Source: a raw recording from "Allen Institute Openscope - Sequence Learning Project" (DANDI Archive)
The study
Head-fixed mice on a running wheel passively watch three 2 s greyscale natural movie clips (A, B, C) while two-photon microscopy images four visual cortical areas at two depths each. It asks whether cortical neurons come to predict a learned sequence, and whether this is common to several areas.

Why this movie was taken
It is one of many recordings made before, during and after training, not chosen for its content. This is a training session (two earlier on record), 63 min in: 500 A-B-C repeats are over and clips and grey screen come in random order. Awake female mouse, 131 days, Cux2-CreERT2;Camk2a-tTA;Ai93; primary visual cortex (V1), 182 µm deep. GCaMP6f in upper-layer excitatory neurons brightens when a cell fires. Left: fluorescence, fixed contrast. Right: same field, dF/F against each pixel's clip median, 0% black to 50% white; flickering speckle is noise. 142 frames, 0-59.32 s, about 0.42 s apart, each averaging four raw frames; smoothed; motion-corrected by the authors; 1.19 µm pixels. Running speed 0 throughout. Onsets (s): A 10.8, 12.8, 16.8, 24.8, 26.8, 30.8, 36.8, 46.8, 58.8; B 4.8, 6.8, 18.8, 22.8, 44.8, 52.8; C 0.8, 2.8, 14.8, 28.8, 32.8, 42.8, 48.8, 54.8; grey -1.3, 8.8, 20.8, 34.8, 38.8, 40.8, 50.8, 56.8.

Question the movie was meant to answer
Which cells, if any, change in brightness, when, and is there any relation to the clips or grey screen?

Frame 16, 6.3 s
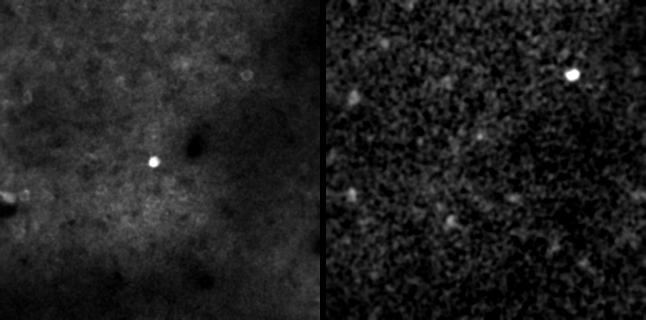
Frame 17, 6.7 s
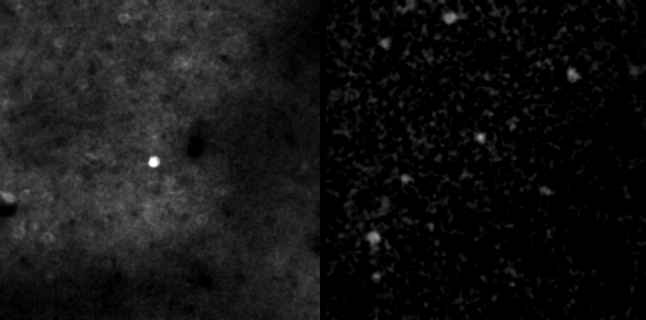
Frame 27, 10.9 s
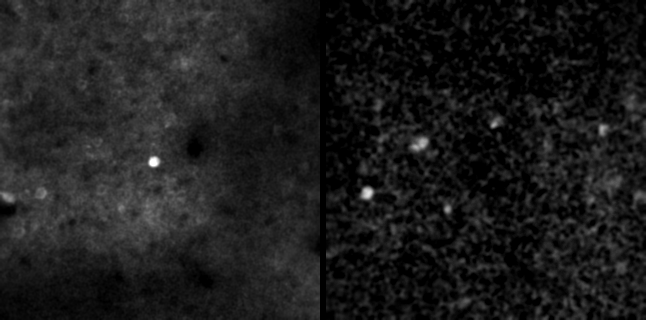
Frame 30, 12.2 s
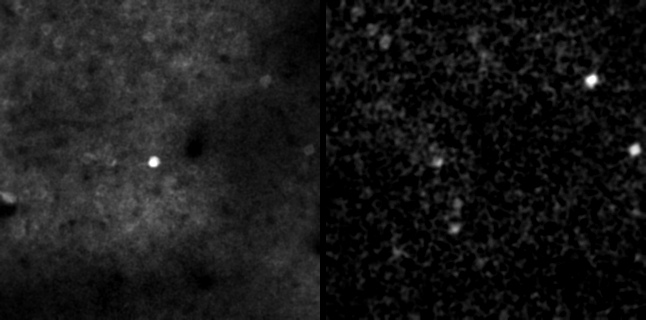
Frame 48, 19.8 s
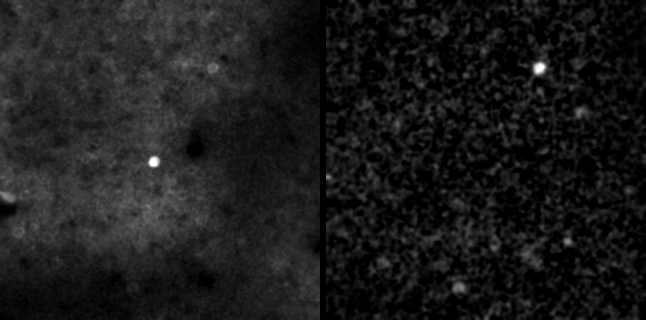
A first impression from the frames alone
A two-neuron relay recurs at the same moments of clip B, whatever preceded B. Seen: the leader peaks about 1.0-1.2 s into B and the follower about 0.4 s later (5.9/6.3, 19.8/20.2, 24.0/24.4, 45.9/46.3, 53.9/54.3 s). The full relay appears in five of six showings, after C, A or grey. Known: layer 2/3 cells give sparse, well-timed responses to movie frames. Inference: successive features within B reach neighbouring receptive fields, or the leader and shared inputs help recruit the follower. The follower's weak response without the leader in the showing from 6.8 s suggests it does not strictly need the leader. The lag is about one displayed frame, so the real delay is poorly known.

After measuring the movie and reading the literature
Two neurons fire in order during one movie
Two neurons about 40 micrometres apart in one mouse's visual cortex lit up one after the other in five of six showings of the same movie clip, but two days later the second lit up strongly twice without the first, so the first is not needed to trigger it.

What causes the order was not tested: that needs stimulation of the leader, receptive fields, and hundreds of showings, none available here. What can be said concerns one pair of cells over ten full showings of clip B.

In this movie the pair fires in order in five of six B showings, after C, A and grey. The somata lie about 41 µm apart. Neither has an above-threshold event starting outside B, and both stay at 5% or less in the same windows of 23 other showings. Fitted onsets are about 0.9 s and 1.48 s into B, a lag near 0.57 s, given an assumed calcium kernel. Averaging four raw frames blurs timing but cannot create a consistent order. Motion is 0.15 px or less, no frames repeat, the signals are separate somata, and neither is saturated here.

The word 'relay' does not hold in its strong form. rec_16015266 is the same V1 field two days later, matched by local registration. Both cells still prefer B (label shuffle p=0.0009 and 0.005). But the follower responds in three of four full showings, twice with the leader within noise, and the strong ordered pair occurs in one of four. The follower is no larger with the leader than without it, and its onset is similar, 1.36-1.43 s. In the main movie the weak follower response in the showing from 6.8 s, also without the leader, is real by template match. The leader is therefore not required.

This is not proof of independence. Whenever the leader was strong the follower responded, six of six, against three of four otherwise (p=0.40). Amplitudes correlate positively but not significantly. The leader was seen without the follower only once, weakly. The leader missed the stricter scan's threshold two days later, and calcium may miss single spikes. A modest facilitation or shared input remains possible.

The best-supported account is that each cell marks its own moment of the clip with its own gain, so the movie sets the order; that different features or receptive fields do so is inferred. A half-second lag is far longer than a synaptic step (established knowledge). Other cells in this field are locked to A or C at other times, though not all perfectly. The weak B-after-B showing is a single case; the LM cell I had used against repetition suppression is clipped by the display and that argument is withdrawn.

The nearest opened paper, PMC8397750, already reports mouse V1 movie responses as brief episodes stable in time and unstable in gain across weeks; PMC8397766 reports events that come and go. No paper from this dataset was found. Only this particular pair is left as new.

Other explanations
1. Relay in which the leader is required: contradicted by 3 of 10 follower responses without a detected leader, two of them strong. About 4%, leaving room for undetected spikes.
2. Leader or shared input facilitates the follower on top of clip drive: not excluded; 6 of 6 versus 3 of 4, p=0.40, and a positive non-significant correlation. Against: no larger follower with the leader two days later (n=1 versus 2). About 15% as a modest contribution; compatible with the best explanation.
3. Repetition or learned-context effect on B after B: one such showing, the weakest; n=1. The LM cell I tried as a check is saturated in the display (49-76 of its pixels at or above 250), so it says nothing about amplitude. Untested; about 15% that repetition explains that showing.
4. Artefact (motion, bleed-through, averaging, display): shift 0.15 px or less, separate somata, surround change 10% or less against 58-150% in the follower, no saturation in the main movie. Under 2%.
5. Running: 0 throughout. Arousal or eye movements: no pupil data, not tested; could set the gain but not easily the B-only timing. Under 5% as the cause of timing.

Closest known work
Nearest, opened: PMC8397750 (Xia et al. 2021; passages). Same: awake head-fixed mouse V1, excitatory two-photon imaging, repeated movie; responses are brief episodes (median 0.66 s) stable in time but unstable in gain across weeks; Fig. 2b caption says neurons are ordered by episode latency. Differs: 30 s movie, weekly sessions, no A-B-C training; no single neighbouring pair in the passages read.
PMC8397766 (passages opened). Same: movie response events that change amplitude, appear or disappear between sessions. Differs: population drift.
PMC10619982 (passages opened). Same: 97% of LGN, V1 and AM-PM cells tuned to movie sub-segments; tuning holds in immobile mice. Differs: electrophysiology, no pair analysis seen.
PMC10212951 (not opened; abstract). Same: stimulus-specific response order in monkey visual cortex. Differs: species, multisite recording, rank order kept though absolute timing changes.
Left as new: only this particular pair, 41 µm apart, and its loosened pairing after two days.

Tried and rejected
Required relay: rejected by rec_16015266.
Statistical dependence of the follower on the leader: not resolved, Fisher p=0.40; amplitude correlation not significant.
LM cell as a test of B-after-B suppression: withdrawn. It is clipped at the display ceiling and one of its earlier 'peaks' was carry-over; it also missed 1 of 10 showings.
Follower frame 21 as noise: rejected.
Phase stability of other cells: the A cell at about 0.8 s is imperfect. Several main-movie showings are weak or absent, and in the showing from 16.8 s it peaked at 1.71 s (65%).
Leader in rec_16015266, frame 129: 3 saturated pixels, so 69% is a slight underestimate.
Different fields: rec_16014663 had 0 listed clip-locked ROIs, rec_16015632 2, rec_16014847 1, rec_16015210 (LM) 4; no test of this pair.
ROI scan picks the best clip and phase per cell; the shuffles repeat that choice, but p has a floor of 0.002.

